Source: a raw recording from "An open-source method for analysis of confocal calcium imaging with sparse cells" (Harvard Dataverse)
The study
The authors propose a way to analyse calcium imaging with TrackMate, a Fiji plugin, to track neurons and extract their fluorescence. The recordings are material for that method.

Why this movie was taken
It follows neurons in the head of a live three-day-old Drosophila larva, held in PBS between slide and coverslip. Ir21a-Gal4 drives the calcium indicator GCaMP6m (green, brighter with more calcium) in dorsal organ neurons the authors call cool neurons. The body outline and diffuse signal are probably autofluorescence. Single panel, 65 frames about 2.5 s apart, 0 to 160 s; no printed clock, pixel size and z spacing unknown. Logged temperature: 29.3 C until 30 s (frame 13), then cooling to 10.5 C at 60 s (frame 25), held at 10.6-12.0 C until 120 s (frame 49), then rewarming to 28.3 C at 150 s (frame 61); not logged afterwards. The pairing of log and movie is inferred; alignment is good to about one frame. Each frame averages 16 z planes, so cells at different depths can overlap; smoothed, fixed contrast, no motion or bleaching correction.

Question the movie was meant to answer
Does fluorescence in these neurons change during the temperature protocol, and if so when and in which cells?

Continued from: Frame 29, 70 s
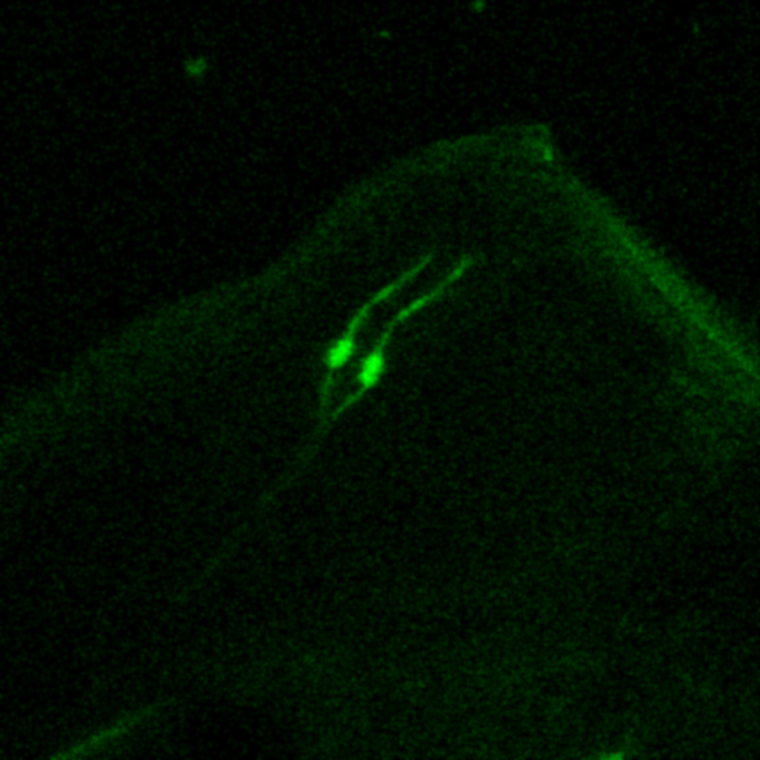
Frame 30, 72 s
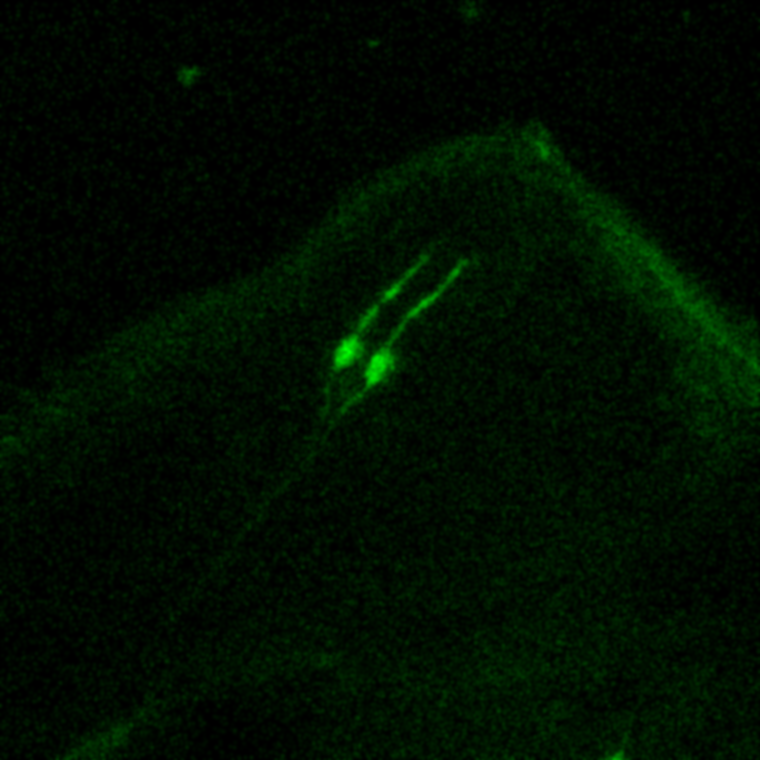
The tissue around the cool neurons springs back, straightening both dendrites, while calcium in the cells stays well above rest. The somata reverse the sideways shift seen at 70 s, while the visible dendrite ends move the opposite way with the head tip. This supports tethering toward the sensory organ and a ganglion in softer tissue. Fluid particles also move opposite to the somata, so drift alone cannot explain it; a relaxing muscle pull or pressure change is likely. The soma-to-end distance shortens slightly as the dendrites straighten, so they are probably not being stretched taut, though tilt could foreshorten them.

GCaMP6m looks dimmer in both soma cores, but each gains a faint fringe on the same side. Movement while the planes were collected probably spreads the signal, so a calcium decline cannot be inferred yet. The gap behind the swelling reopens in one dendrite. Its recurrence fits a thin junction there, but its coincidence with movement keeps a depth effect likely.

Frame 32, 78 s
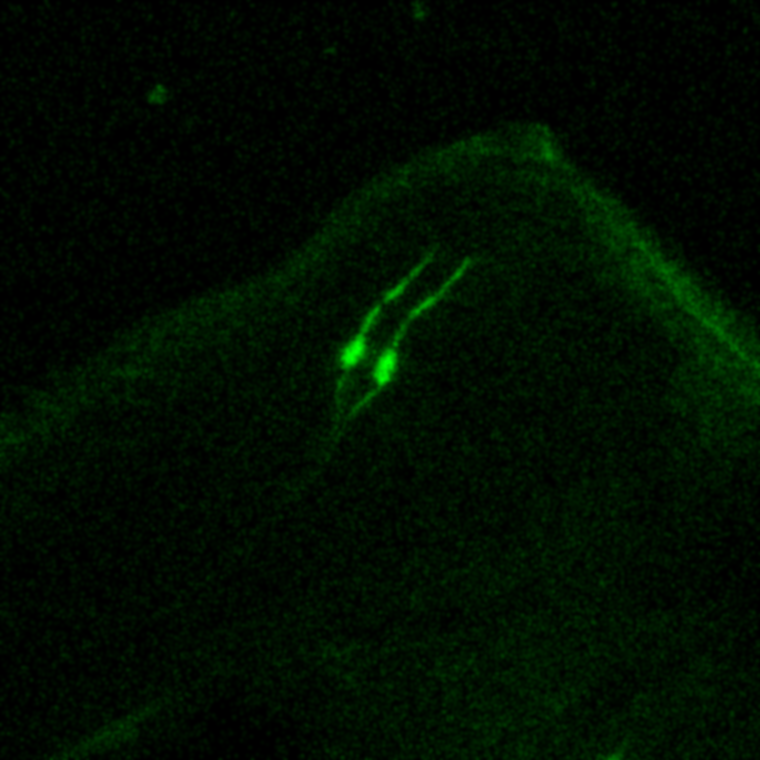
Both cool neurons keep their calcium high 18 s into the cold hold, though not at its peak. GCaMP6m is again bright in compact soma cores by 75 s while the side fringes disappear, so much of the extra dimming at 72 s was motion smear. A slower fall remains underneath: the soma that was most active at the end of cooling is now about a quarter below its plateau, and its neighbour about a tenth. This fits partial adaptation over continued cold-driven calcium entry, though slow clearance and indicator decay in the cold could contribute, and earlier clipping makes the true loss uncertain.

The ganglion and sensory organ shift out of step. The somata move sideways first, bending the dendrites again while their visible ends hold nearly still; by 78 s those ends move with the head tip and the somata follow less. This is consistent with forward tethering. Fluid particles then travel the opposite way, so drift alone does not fit.

The far axon strand fades while the axons near the somata stay visible, so depth is the likelier cause. One dendrite's gap fills at 75 s and returns at 78 s, again consistent with a thin junction whose visibility varies with depth.

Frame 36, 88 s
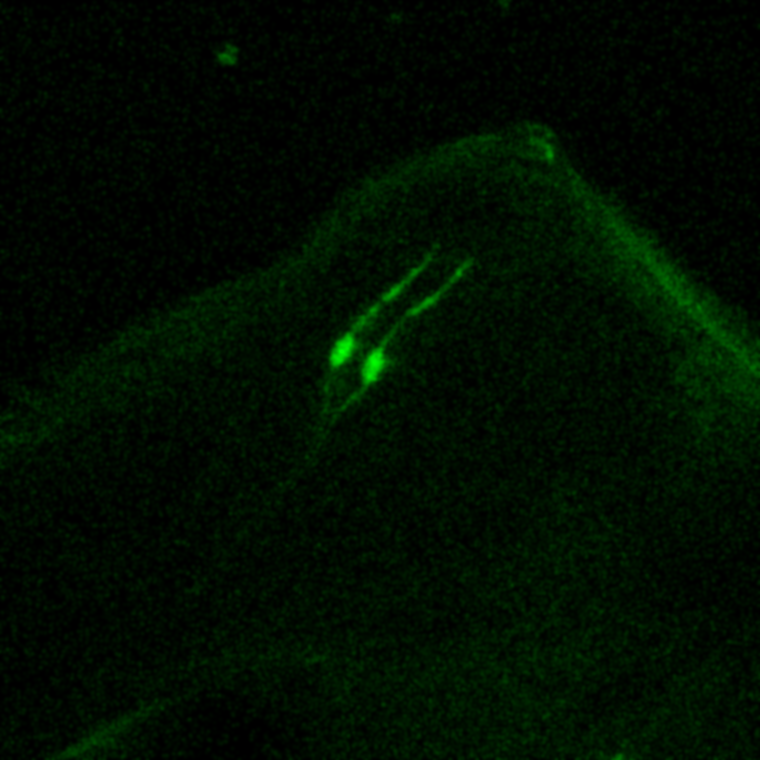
Both cool neurons still hold calcium well above rest 28 s into the cold hold, long after the cooling ramp ended, but one is adapting faster. GCaMP6m in the soma that filled the display at the end of cooling has drifted down to nearly a third below its plateau, while its neighbour, with the dimmer axon, had lost only about a tenth by 85 s. Partial adaptation over continued cold-driven calcium entry fits this, though slow clearance in the cold could still contribute. By 88 s the neighbour's soma and dendrite base look mottled and drop further, just as the tissue moves, so that extra dip is probably motion smear.

The ganglion barely moves until 85 s, then shifts sideways in one frame while the head tip and the fluid particles almost stop, which points to local tissue deformation, probably muscle pull or pressure, or to a jerk while the planes were being collected. The dendrites straighten and the soma-to-end distance lengthens, unlike at 72 s, as if slack were taken up between a mobile ganglion and a tethered end, though tilt could contribute. The dendritic gap seen at 78 s largely fills, so a complete break is unlikely.

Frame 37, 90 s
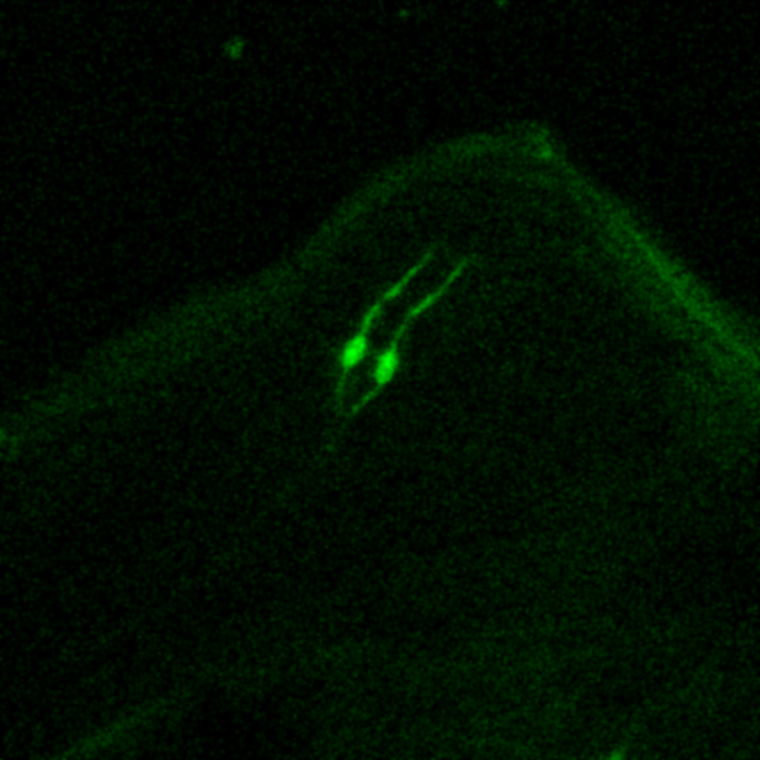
The ganglion springs back sideways 30 s into the cold hold, while calcium in both cool neurons stays well above rest. The somata reverse the shift seen at 88 s, yet the dendritic swellings and visible forward ends barely move. Each dendrite therefore bends between its soma and swelling, and the soma-to-end distance shortens. This supports slack in the dendrite base and tethering farther forward, probably by the sensory organ or its support cells. A relaxing muscle pull or pressure change is likely. Fluid particles move partly the same way as the somata, but drift alone cannot explain the still dendrites.

GCaMP6m again fills the mottled soma and its dendrite base more evenly, so the dimming at 88 s was mostly motion smear or a depth change, not calcium decline. The axons near the somata look clearer while the shared strand and tip spot fade, so tilt probably contributes. The sustained signal continues to favour ongoing cold-driven entry, without excluding slow clearance.

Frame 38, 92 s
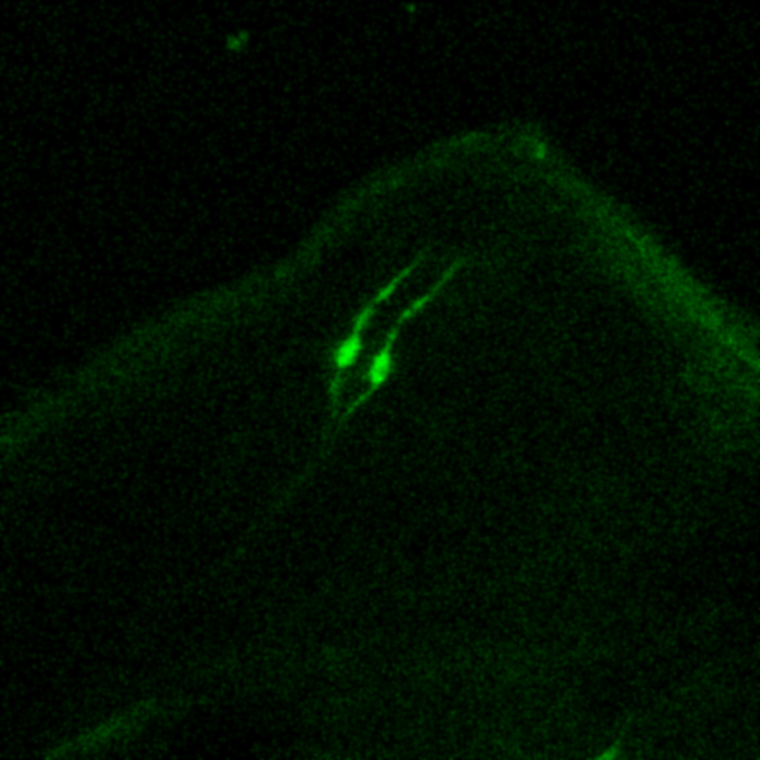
Both cool neurons keep their calcium high 32 s into the cold hold. GCaMP6m in the two somata stays close to its 90 s level, with no change beyond flicker. The response therefore still outlasts the fall in temperature, which continues to favour ongoing cold-driven calcium entry, without excluding slow clearance.

The tissue now moves differently. The somata, dendritic swellings and head tip shift sideways by similar amounts, so the bends in the dendrites largely persist. Fluid particles move the opposite way, so a bulk flow of the preparation does not explain it. The head probably swings or rolls as a unit, driven by muscle or pressure farther back, unlike the ganglion's independent spring-back at 90 s.

The shared axon strand can again be followed faintly toward the brain, while one head flank becomes more diffuse. With the somata steady, tilt explains this better than new axonal calcium. One dendrite's swelling splits into two beads, but movement or depth could cause that.

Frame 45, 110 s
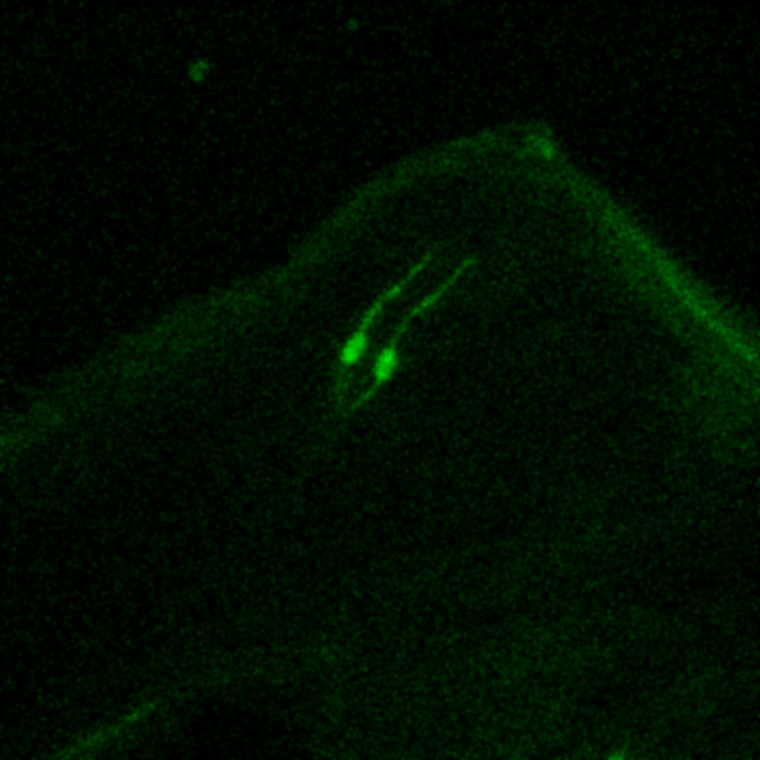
The cool neurons remain active 50 s into the cold hold, but their calcium is now clearly falling in both. GCaMP6m in the two somata holds through 100 s and then drops in every frame, so that by 110 s each is about a fifth to a quarter dimmer than at 92 s, and one stands at roughly two thirds and the other at just over half of its level during cooling. The dendrites and near axons dim as well, while the cuticle does not follow and the somata barely move, so motion, focus or general bleaching is an unlikely cause. Adaptation is the simplest reading: entry is decreasing although the head is still at 10.6-12 °C. Bleaching of the indicator itself, or slight warming within that range, could contribute. Other work on these cells reported only a subtle decline over a 60 s hold (PMC8055001). The shared axon strand has faded since 95 s, before the somata dimmed, so depth probably dominates there.

At 95 s the head tip and forward dendrites move one way while the somata slip slightly back, bending the dendrites sharply; by 98 s this reverses, fitting forward tethering and a softer ganglion, unless the somata and ends were simply imaged at different moments of a jerk. The neurons then barely move although fluid particles keep travelling, so the ganglion is not carried by that flow. The two beads I noted at 92 s merge by 95 s, so they were probably a movement or depth effect.

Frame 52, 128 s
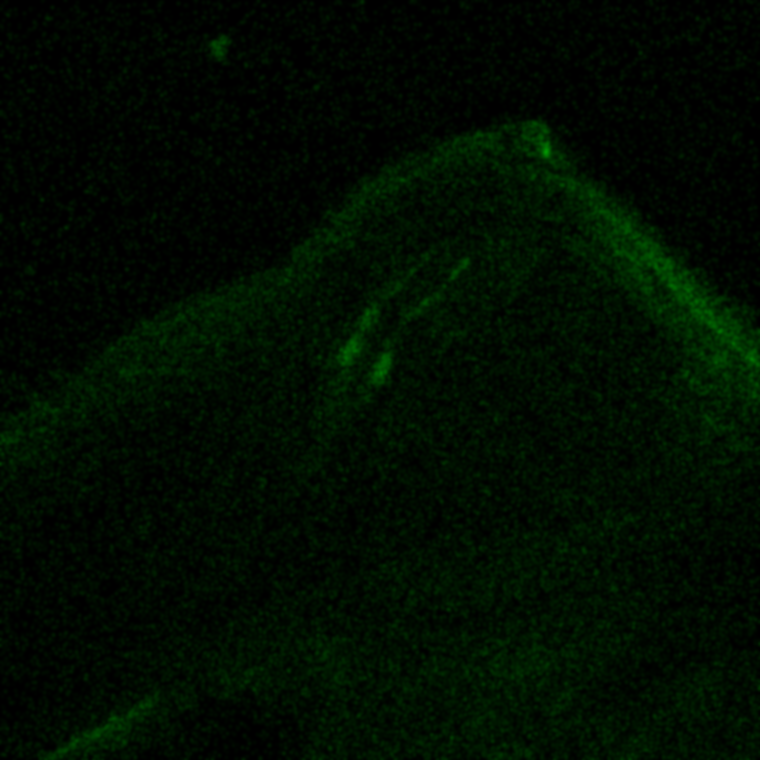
Both cool neurons switch off as rewarming begins, from a level already reduced by adaptation. GCaMP6m in the somata goes on falling late in the hold and by 118-120 s stands at somewhat under half of its cooling plateau. From 120 s, when the log turns upward, the loss becomes several times faster: the signal halves within about 5 s and falls in every frame. By 128 s one soma is below its own pre-cooling level and the other only slightly above. The cuticle stays bright, the tip spot sharpens and the somata hardly move, so bleaching, motion or depth alone cannot explain the fast fall.

Warming has probably closed the Ir21a-dependent channels, letting clearance outpace entry. The head is still only about 17 °C, a temperature at which these cells were strongly active during cooling. The direction of change therefore matters, as well as cold. The slower earlier fall began about 18 s before rewarming, too early for misalignment of the log, so two processes are probably at work: adaptation in steady cold and shut-off on warming. The fast loss also suggests that some entry had continued during the hold, although warming itself speeds pumps and indicator decay and slightly dims GCaMP.

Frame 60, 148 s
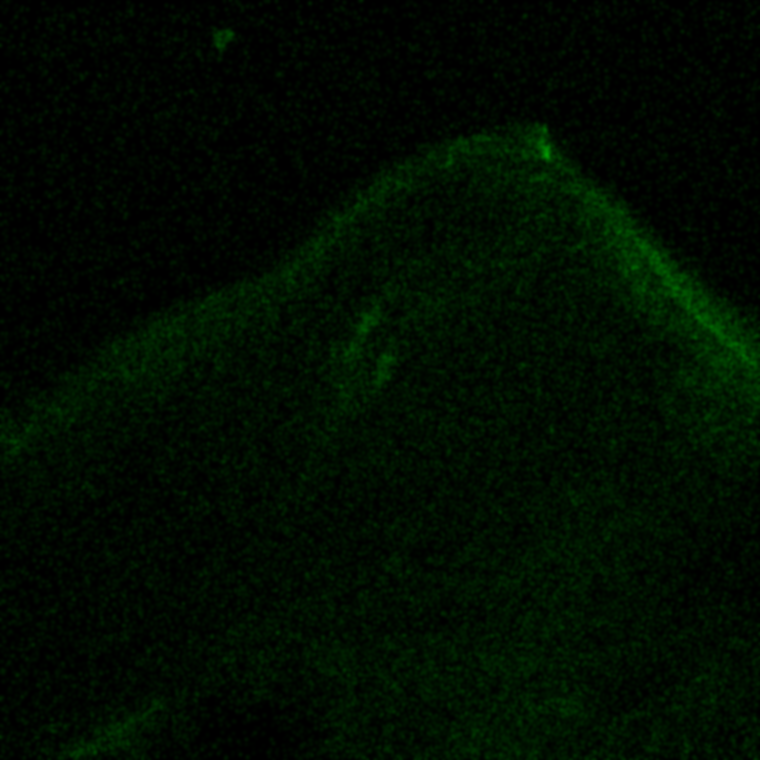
Both cool neurons finish switching off and then stay quiet as warming continues. GCaMP6m keeps falling in their somata until about 135 s, so I was early in placing the second soma near rest at 128 s; afterwards it changes only slowly to 148 s. The dendrites sink into background by about 138 s, while the head-tip spot and cuticle beside it persist and the somata hardly move, favouring calcium clearance over motion or depth. The log puts 135 s near 22 °C, so the low level is reached well before the head is warm again, consistent with warming itself closing the Ir21a-dependent channels. The first-responding soma sinks to less than half of its pre-cooling level, whereas its neighbour stays near its own. Bleaching common to all cells would not single out one, so the first cell was probably partly active at the start and is now suppressed by warming, though a depth change could add to its loss.

The fading streak separates into two patches, and the forward one ends brighter than the soma behind it. A dendrite base would be expected to fade with its own soma, so a third soma that responds little or not at all, lying ahead of the others, is now the likelier reading. In other work the most anterior of the three cool cells is the B-type (PMC11459462).

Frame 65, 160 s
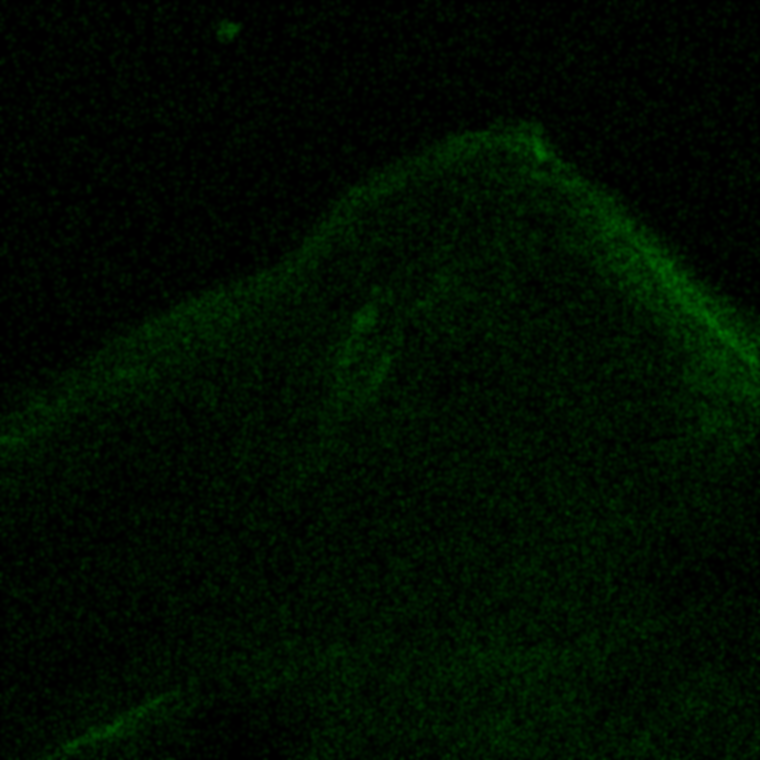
Both cool neurons stay quiet as the logged warming ends at 150 s, and remain so in the unlogged last ten seconds. GCaMP6m in their somata stays low with no rebound, so calcium entry has not resumed. The level is not the starting one: the first-responding soma ends at about a third of its pre-cooling signal and its neighbour at about two thirds, while the cuticle has lost only about a tenth. Bleaching of the indicator may account for the neighbour's loss, but the first cell's larger drop suggests that it was tonically active at 29 °C and is now held lower, by the recent warming or by lasting adaptation. Depth could contribute.

The forward patch becomes rounder and more compact by 160 s and outlasts the soma behind it, while the patch beside it thins. This favours a third, weakly responding or silent soma over a dendrite base, although the tip spot fades as a deeper strand sharpens, so tilt cannot be excluded. A faint forward strand, probably a dendrite, appears only briefly, without lasting soma brightening.

Overall, two cells switched on at cooling onset, adapted during the cold hold to about half of their signal, and switched off on rewarming. This fits sensitivity to falling temperature with a partly sustained response to cold, although without a control the movie cannot show that Ir21a itself is responsible.

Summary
Dorsal organ cool neurons turn falling temperature into depolarization and calcium entry. In other work this requires Ir21a, Ir25a and Ir93a (PMC8055001). At about 29 °C (0-25 s) the cells were near rest, with GCaMP6m dim. One soma rose slightly at 28 s and jumped with its dendrite at 30 s, as cooling began; the neighbouring soma followed at 32 s and matched it by 38 s. Bipolar cells became visible, with dendrites running forward, each with a swelling that is probably its dendritic bulb, and axons converging toward the brain. Both stayed near plateau to the end of the ramp. In the cold hold one cell declined from about 65 s, the other mainly after 100 s, and both had lost about half of their signal by 118 s while still above rest. From 120 s rewarming switched both off several times faster, with GCaMP6m reaching a low level by about 135 s and no rebound by 160 s. The response was therefore a reaction to cooling plus an adapting response to cold. The somata also shifted against the head tip at times, bending the dendrites, probably through muscle pull or pressure changes.

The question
The movie answers the question clearly for two neurons and only partly for the rest. Fluorescence rises at 30-38 s, stays high through cooling, falls slowly during the hold (to roughly two thirds and just over half of plateau at 110 s) and quickly from 120 to 135 s. Both cells respond, one a few seconds earlier. The cuticle does not follow, so motion, depth or general bleaching cannot explain the main change. Two sister recordings show the same sequence: rise near 30 s, slow decline in the hold, sharp drop after 120 s. The forward patch, probably a third soma, shows no clear response of its own. Clipping during the plateau, inferred alignment, possible indicator bleaching and the lack of a control leave amplitude, the exact degree of adaptation, threshold and dependence on Ir21a open.

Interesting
1. The cells switch on near 29 °C but are off by about 22 °C during rewarming, and the first-responding soma ends at about a third of its starting signal while its neighbour keeps about two thirds. A-type cool cells respond at about 32 °C on a cooling ramp in other work (PMC11459462), so the first cell may have been tonically active at the start and then inhibited by warming. The dependence on direction is fairly sure; the undershoot is moderately likely, since bleaching or depth could add to it. Test with temperature staircases, voltage recording and a calcium-insensitive reference.

2. The forward patch is nearly as bright as the soma behind it before cooling and about twice as bright at the end, and both sister recordings show a similar patch ahead of the responding somata. It is probably the third cool cell, whose most anterior member is the B-type (PMC11459462). Its lack of an evident response near that cell's 26 °C threshold is puzzling, though the neighbour's lit dendrite could mask a small one. In other work hypertonic conditions weaken B-type responses, but nothing here reports tonicity. Test with nuclear labels, unprojected stacks and B-type markers.

3. The cells adapt by about half in a 60 s hold, more than the subtle decline reported before (PMC8055001), and at different rates. A falling receptor current is likely, but bleaching or slight warming could contribute. Test with longer holds, a reference fluorophore and a second cooling step.

4. The dendrites bend between mobile somata and forward ends that look tethered, with a recurring gap behind one swelling that could be the ciliary constriction (PMC12169854). The bends often last a single frame, so uneven timing across planes could mimic them. Confidence is low to moderate. Test with fast single-plane imaging, membrane markers and electron microscopy.

